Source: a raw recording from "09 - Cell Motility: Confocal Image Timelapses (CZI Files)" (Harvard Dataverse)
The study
Live cells with a constitutive red reporter were imaged hourly in hydrogels (3D culture inferred) for motility tracking. Cell type, species and gel composition are not stated. Conditions are Control, Stiff and CondMed (inferred: untreated, stiffened gel, conditioned medium), each with three gels and three fields per gel, in four sessions.

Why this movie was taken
It is one recording of that set, Control gel 1, field 1, not chosen for what it shows. Left (grey): red reporter, maximum projection of 27 confocal planes (nominal step 5.67 µm). Right: the same signal in red over brightfield, middle plane only, used by the authors to track gel drift. Both panels show one 639 µm field, 10x/0.30, 1.07 µm per pixel. There are 11 frames, 1 h apart, labelled hours 2-12; what hour 0 marks is unknown. Drift is uncorrected, so motion shared by the whole field is gel or stage drift. Cells can brighten or fade by moving in depth; the brightest parts saturate. Brightfield also shows objects outside the imaged depth, so lack of red does not mean lack of reporter. Large round outlines in brightfield are unidentified.

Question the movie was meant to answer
Do reporter-labelled cells change position or shape in the control gel over these hours, beyond any drift of the gel itself?

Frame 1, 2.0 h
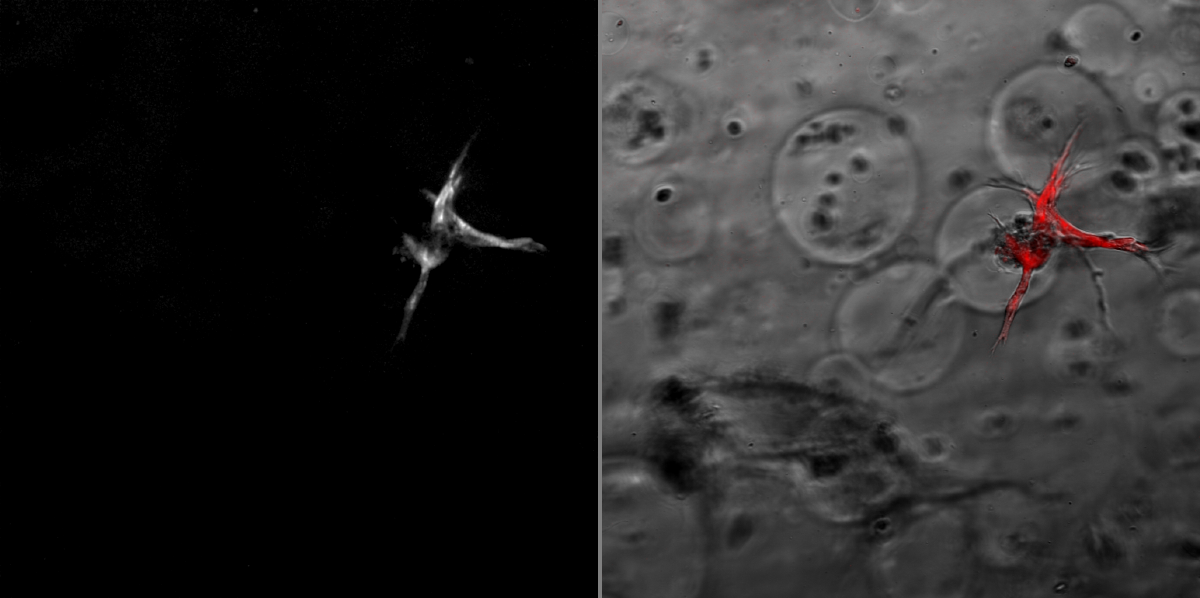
The system is a reporter-expressing cell, or a tight group of cells, living inside a hydrogel. In other 3D gels, spread cells extend actin- and microtubule-supported protrusions, grip the matrix through adhesions and pull with actomyosin. Moving the body usually also requires the matrix to yield, be degraded or offer gaps. This series asks whether, in the control gel, such protrusions lengthen, retract or carry the body forward over ten hours, beyond any drift of the gel.

At this first time point the cell is already spread and branched, so it had established protrusions before the recording began. Three main reporter-filled arms radiate from a compact centre, spanning roughly 240 µm between opposite tips. That is large for one cell, so two or more touching cells remain possible. The arms taper, and the sideways one ends in a small, frayed tip, probably a site of matrix probing. Darker pockets in the centre may be reporter-excluding nuclei or vacuoles, or gaps between cells.

Brightfield shows further slender processes around the same centre with little or no reporter signal; these may be too thin or dim to register, or belong to a neighbour. The large spindly structure elsewhere in the gel, also without signal, is probably out-of-focus cells. One frame cannot show which arms are advancing.

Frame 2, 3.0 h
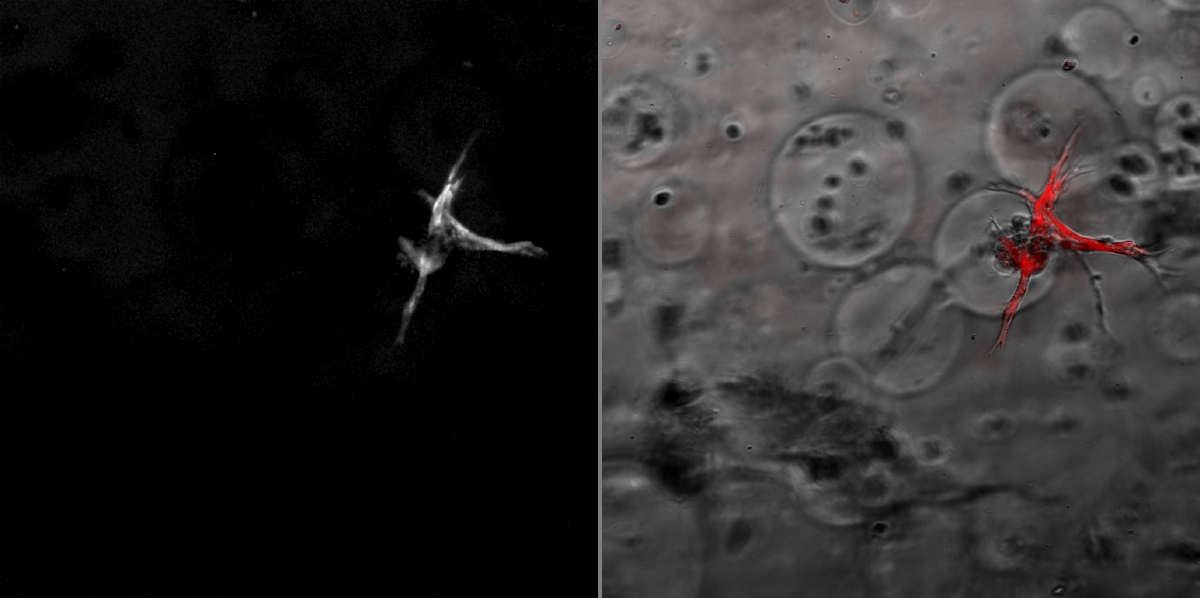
The reporter-filled cell or cell group holds its shape over this hour: its three arms keep their lengths and branch angles, and their tips stay in place within a few micrometres, no more than the slight shift of the nearby gel landmarks. The arms are therefore neither advancing nor retracting measurably, and the centre is not being carried forward. Adhesions and contractile tension are probably balanced across the opposing arms, although a surrounding matrix that confines the cell could give the same result. Hourly sampling could also miss brief extension and retraction at the frayed tip.

The large spindly structure without detectable reporter changes more. Its dark strands rearrange while the round outlines beside it stay nearly still, so whole-field drift does not explain it. If these are cells, they may be reshaping or moving in depth, but blur prevents a choice. The faint new haze across the gel looks like raised background rather than reporter spreading from the cell.

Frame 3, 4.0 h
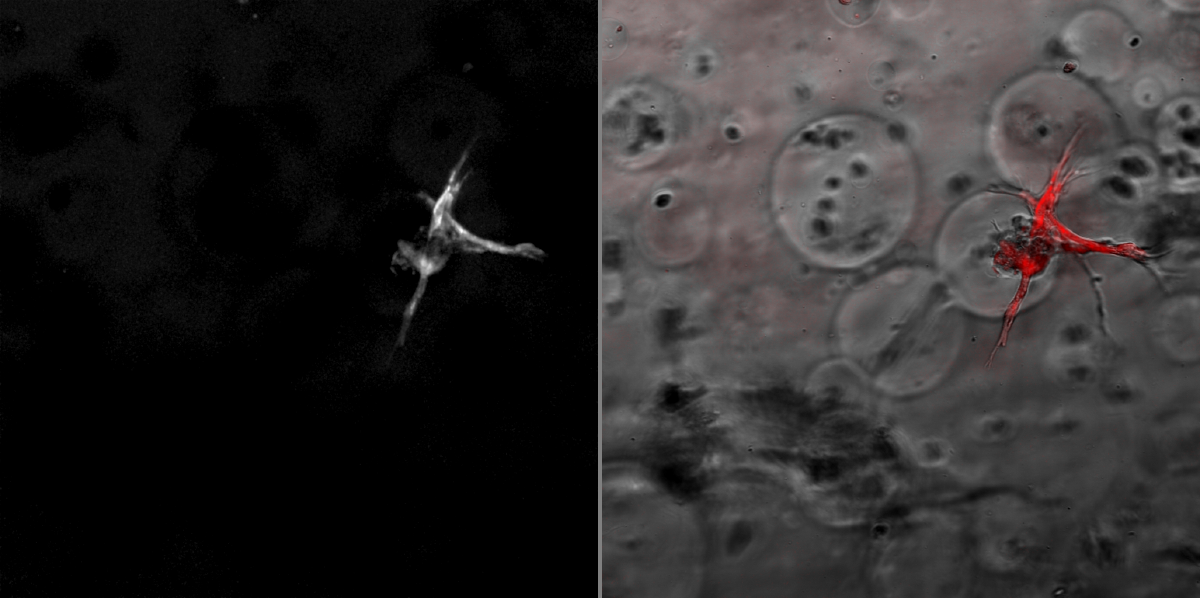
The cell or cell group is remodelling one protrusion tip while the rest of it stays anchored. The lower arm ends in a fork. Its longer prong, whose faint reporter-filled thread was already present at 2 h, now reaches roughly 5-10 µm further than at 3 h after allowing for the 2 µm gel shift, and brightfield shows the advance too. The shorter prong draws back by a few micrometres. Such unequal behaviour of neighbouring prongs probably reflects local actin-driven probing of the matrix, in which one contact is extended and another given up. The sideways and upper arms keep their lengths and move only with the gel, so the body is not being carried along.

On the centre's outer side, opposite the sideways arm, the reporter outline becomes more ragged, with a clearer dark pocket. Membrane ruffling, vacuoles or shifting cell borders could each explain this.

The spindly structure rearranges again, and its straight, sheared edges hint that it moved during the scan. That is fast for crawling cells, so my earlier reading of it as out-of-focus cells is less secure; loose material is possible. The haze spreads but stays dark over several round areas, which still favours background over released reporter.

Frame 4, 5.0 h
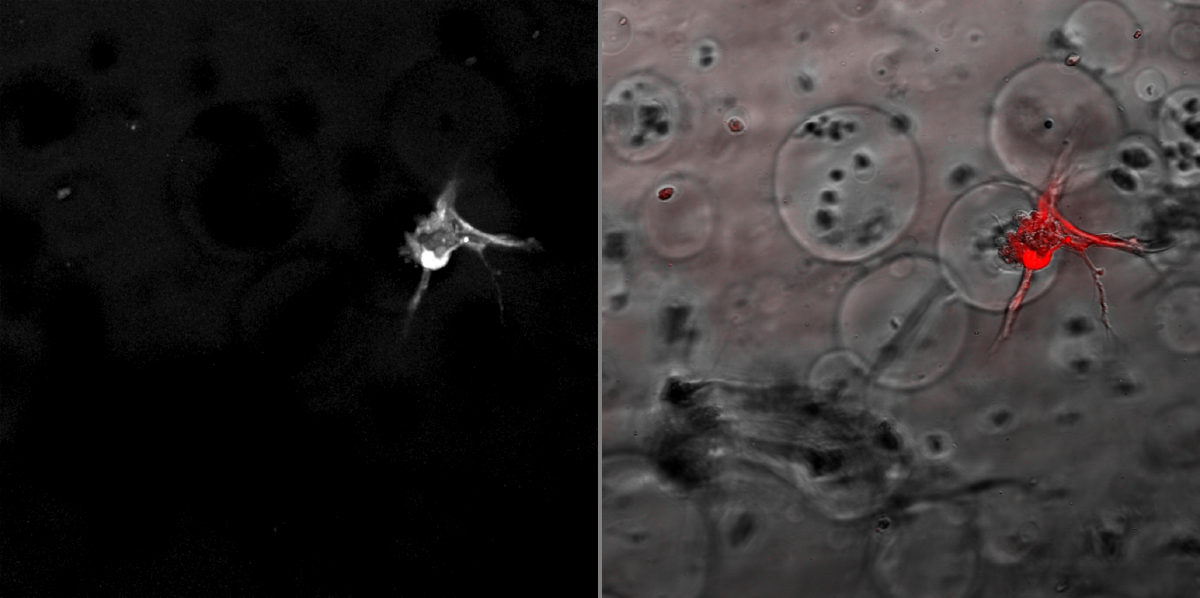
The cell or cell group probably has not reorganised this hour; a different depth of it has come into view. Its reporter now shows a compact, lobed centre with a saturated, rounded body about 30 by 20 µm at the root of the lower arm, while the upper arm and a short outer branch beside it fade and blur. Read alone, that would suggest contraction, or rounding before division or death. Brightfield, however, showed the same lobed mass, with the lower arm leaving it and the side branch beside it, from 2 to 4 h, at a similar size. The reporter has thus become detectable in parts that were already there.

The gel supports this. It moved about 8 µm sideways, the round outlines and their contents sharpened together, and small particles far from the cell that had carried almost no signal became bright while another near the field's edge lost its signal. Cells cannot cause that across the whole field, so the imaged depth shifted by an unknown amount. Some true rounding could be hidden within the shift, but nothing here requires it.

Brightfield still follows the lower process to about where its longer prong ended at 4 h, so it has neither drained nor withdrawn visibly. The slender side branch, previously seen only in brightfield, now carries reporter, so it probably belongs to this cell or group and not to an unlabelled neighbour.

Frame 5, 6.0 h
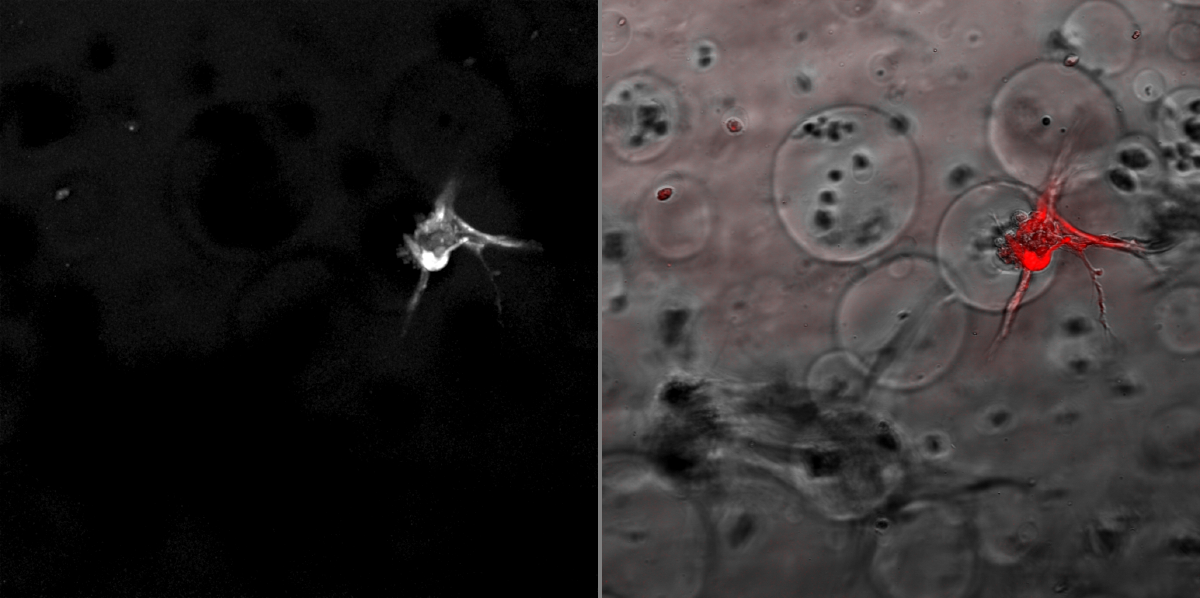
The cell or cell group is anchored and keeps its branched form now that the imaged depth is steady again. The saturated rounded body remains at the root of the lower arm with the same size and outline. The upper and sideways arms and the slender side branch keep their lengths and move only the 1-2 µm that nearby gel landmarks do. Adhesions probably hold the arms under balanced tension, though confinement by the gel would look the same.

The body has neither split into daughters nor rounded up further, and the arms have not fragmented. That gives no support to division or rapid death, though a slow mitosis remains possible. That the form holds as soon as the view is stable fits the earlier change being one of depth, not a continuing contraction.

The spindly structure keeps its dark end masses in place while the strands between them blur and rearrange. The gel around it stays in focus, so the strands themselves are moving; its identity stays open.

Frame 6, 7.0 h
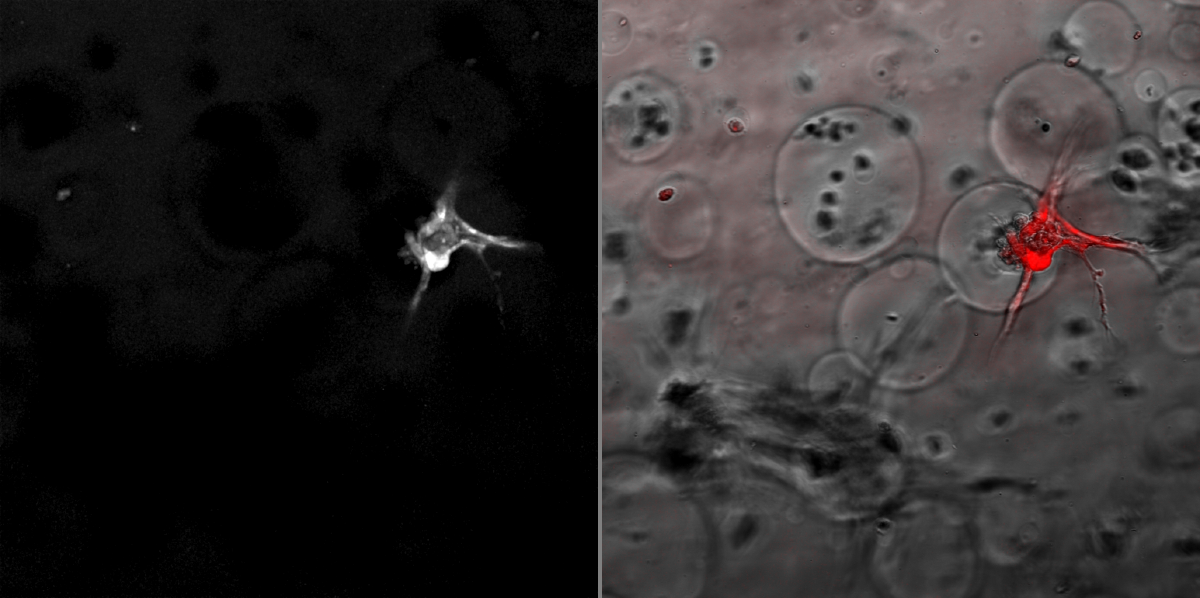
The reporter-filled cell or cell group stays anchored for a second hour at this imaged depth. Its centre and its upper and sideways arms move only the 1-2 µm that the nearby round outlines do, so the body is not migrating. The rounded body stays bright at the root of the lower arm and shows no division, which further weakens mitotic rounding. The reporter fades a little sooner along the lower arm, but brightfield still shows the process, so slight thinning or a small depth shift is likelier than withdrawal. Adhesions probably keep the arms under steady tension.

The spindly structure without detectable reporter still shifts its strands between fixed dark end masses, and a strand beside it now looks fanned. A small particle seen within a neighbouring round outline moves about 13 µm relative to that outline. This local motion is not gel drift; the outline could enclose fluid, or the particle could lie at another depth.

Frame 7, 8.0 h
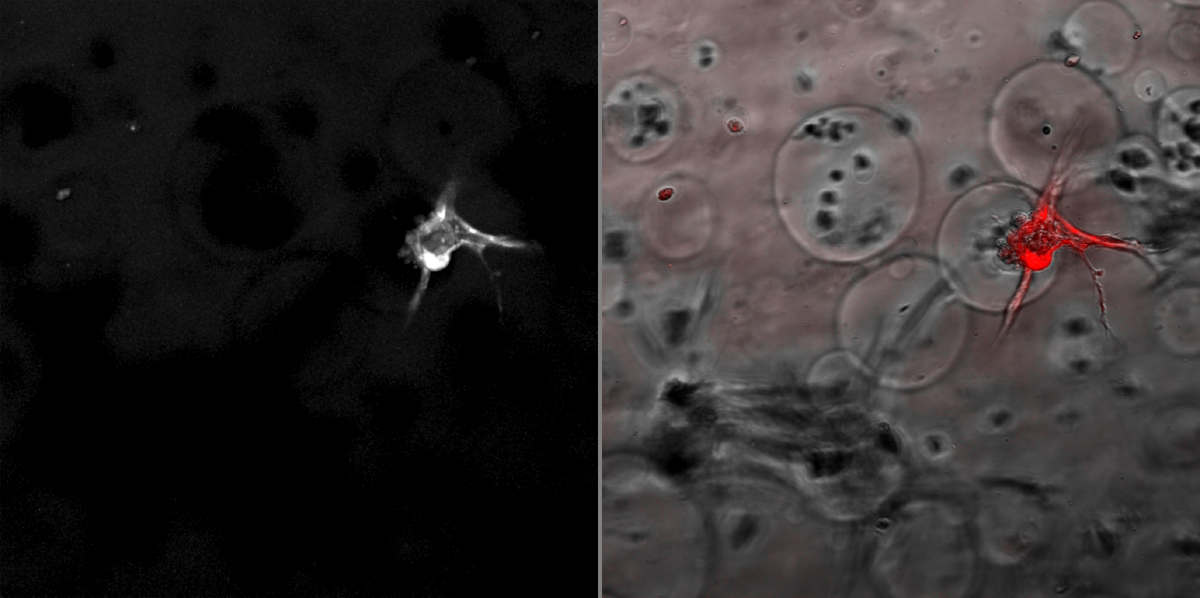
The reporter-filled cell or group stays anchored for a third hour at this imaged depth. Its centre and its upper, lower and sideways arms keep their positions to within about a micrometre, as do the neighbouring round outlines, so it is neither migrating nor measurably extending. The rounded body remains at the root of the lower arm without dividing, and the arms have not fragmented. This favours a stable, adherent state, probably under balanced tension, over mitotic rounding or rapid death. The far end of the slender side branch is fainter in reporter, but brightfield still shows it, so withdrawal is not supported.

The small particle within the neighbouring round outline moves about 16 µm further and turns, while the outline stays put. That is more consistent with loose material drifting, perhaps in fluid, than with gel drift, though crawling is not excluded.

The unlabelled spindly structure again shifts its strands between fixed end masses. The fanned strand beside it now contains a dark, thickened stretch, like the body of a spindle-shaped cell between two tapering ends. It carries no detectable reporter, so it could be a cell outside the imaged depth or one without reporter; one frame cannot show whether it travels.

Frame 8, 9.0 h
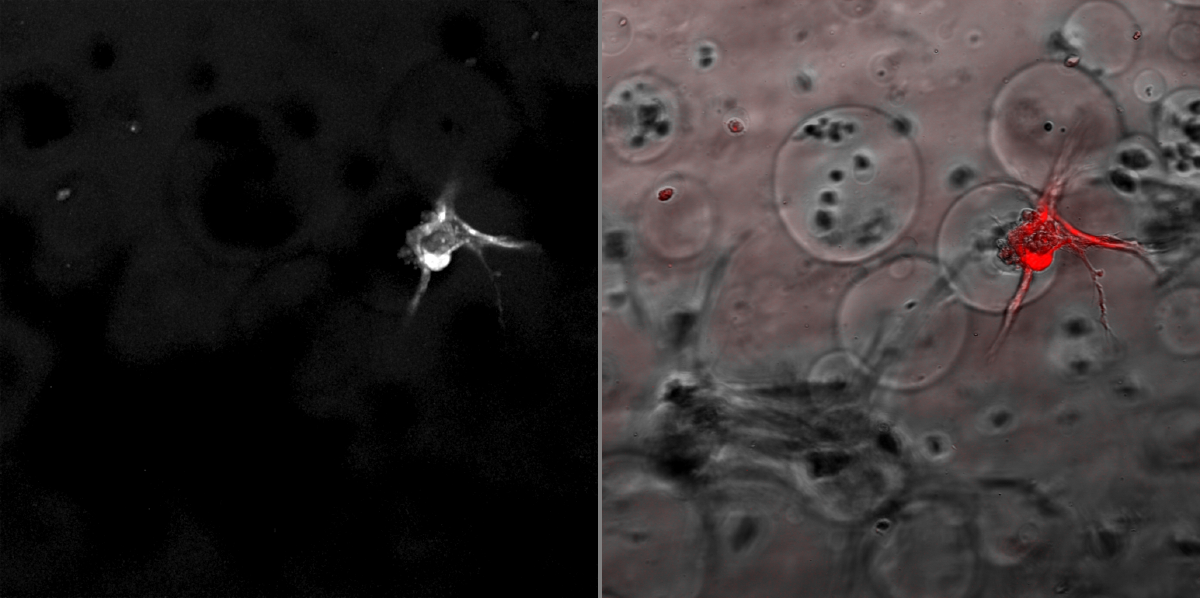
The reporter-filled cell or cell group stays anchored for a fourth hour at this imaged depth. Its centre, rounded body and reporter-filled arms hold position to within about a micrometre, as do nearby round outlines. It is not migrating, and the undivided body makes mitotic rounding still less likely. In brightfield the lower process can perhaps be followed slightly further, but its reporter does not lengthen with it, so a small depth shift is as likely as tip extension. Steady tension through adhesions, or confinement by the gel, would both explain the standstill.

Beside the unlabelled spindly structure, the strand becomes one slender, continuous process that reaches further toward the large round outline, and its dark, thickened body lies about 40 µm further along the same line. The gel landmarks beside it stay still and in focus. A tapered body advancing along its own axis behind a leading process is what an elongated, crawling cell would do, so a migrating cell is now the likelier reading. A fibre swinging into focus remains possible from a single hour's step.

The small particle drifts only about 7 µm, slower than last hour, which fits irregular passive movement.

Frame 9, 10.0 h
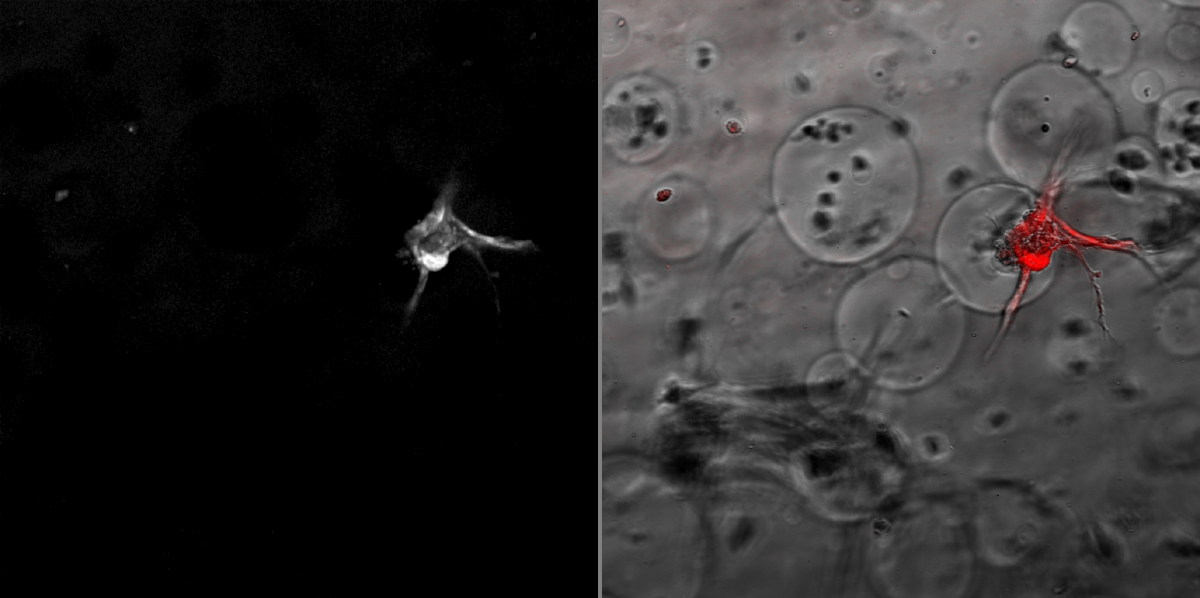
The reporter-filled cell or group stays anchored for a fifth hour at this imaged depth: its centre, rounded body and main arms shift only the 2-3 µm that neighbouring round outlines do. The body remains undivided and the arms intact, still fitting steady adhesion or confinement. The upper arm's reporter reaches no further than before and its brightfield length is unchanged.

The haze across the gel falls sharply within this hour, and the cell dims by about a quarter with it. Other gels imaged in this series lose their haze at the same hour, so the fall comes from the imaging or shared conditions. It need not mean that this cell has lost reporter, and it makes accumulating reporter released by the cell still less likely.

The slender, unlabelled object beside the spindly structure moves on along its own axis by roughly 30 µm. Its tip now reaches the edge of the large round outline while its rear is thinning away from the structure it left. Front advance with the body and rear following supports a migrating, spindle-shaped cell over a fibre tilting through focus.

Inside the neighbouring outline, one dark particle stays with the gel. Another lies roughly 35 µm from its last position, if it is the same one, which favours loose material, perhaps in fluid.

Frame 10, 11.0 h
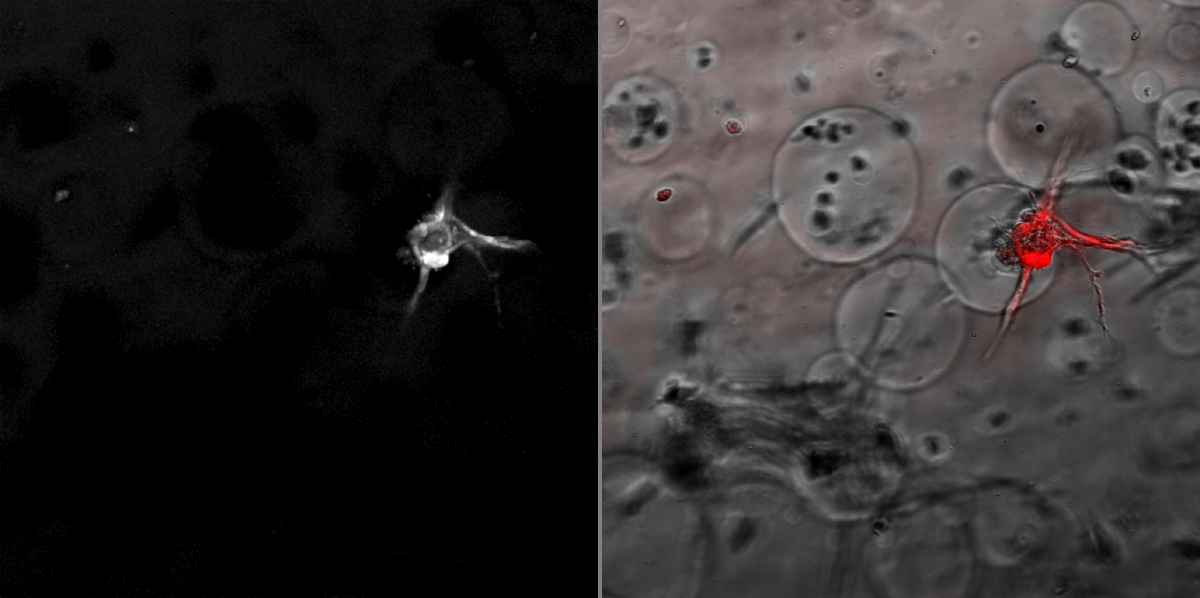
The reporter-filled cell or group stays anchored for a sixth hour at this imaged depth. Its main arms and side branch keep their lengths and positions to within about a micrometre, as do neighbouring round outlines, so it is neither migrating nor clearly extending. The bright body at the root of the lower arm looks more irregular, and a dark pocket beside it is better defined. Cytoplasm may be shifting slightly around a nucleus or vacuole, but a small focus change would look the same. No division is visible.

The haze returns after falling at 10 h, as it does in other gels of the series. That reversal points to fluctuating background, not reporter steadily released by the cell.

The unlabelled spindle-shaped object has moved a further 20-30 µm along its axis. It now lies against the large round outline, clear of the spindly structure it set out from, and appears as a gap in the haze because it blocks or excludes that signal. A free body that keeps its long axis while it travels is most simply a crawling cell, out of the imaged depth or without reporter. Other unlabelled strands darken near the sideways arm's tip and reach toward the base of the upper arm, so neighbouring material is mobile where this cell is not. Small particles inside two outlines move roughly 15 µm while the outlines stay put, still consistent with loose material.

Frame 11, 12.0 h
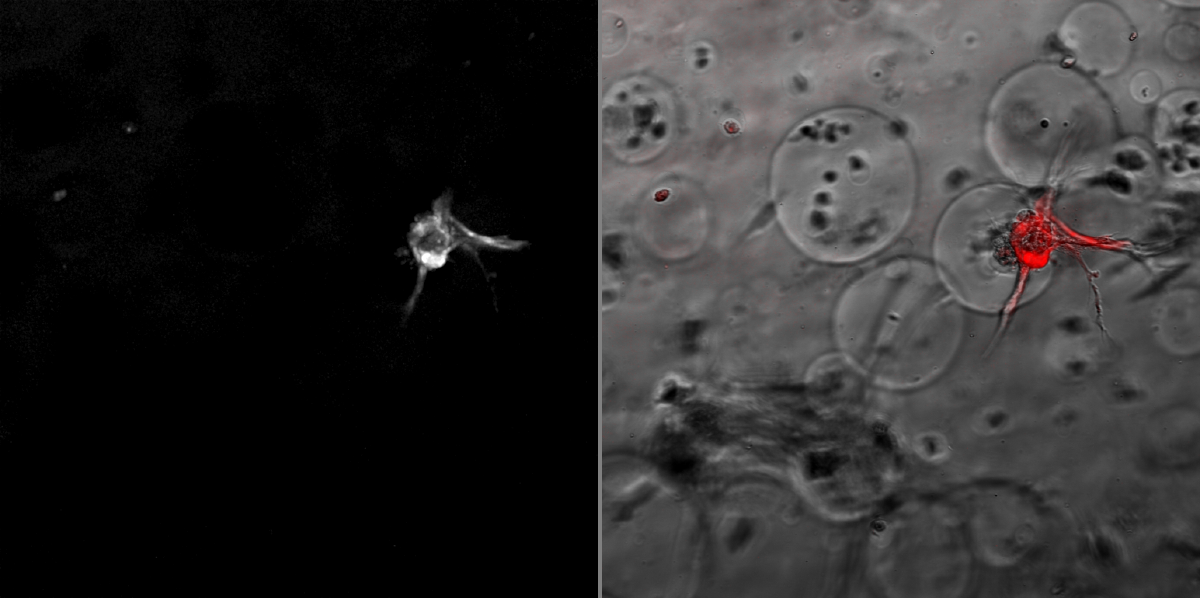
The reporter-filled cell or group ends the recording still anchored, a seventh hour at this imaged depth. Its centre, lower and sideways arms move only the 2-3 µm that neighbouring round outlines do. Reporter now stops sooner along the upper arm and side branch, but brightfield still shows both processes. With the haze falling again, lower detected signal or a depth shift is likelier than retraction.

The dark pocket persists beside the bright, undivided body, and rounded lobes still edge the centre. Blebs, vacuoles or neighbouring cells could each produce these; their persistence without arm fragmentation gives no support to rapid death.

Across the series, this cell or group shows no clear net migration beyond gel drift. The only large change in its reporter, at 5 h, came with a shift of the imaged depth, and brightfield shows the lobed centre before and after it, so contraction is not supported. Balanced adhesion or matrix confinement could explain the standstill.

The unlabelled spindle-shaped object is shorter and thicker, its body now close against the large round outline. If it is a cell, as its steady axial travel suggests, it has probably drawn up its rear behind a stalled front; part of it could instead have left the focal plane.

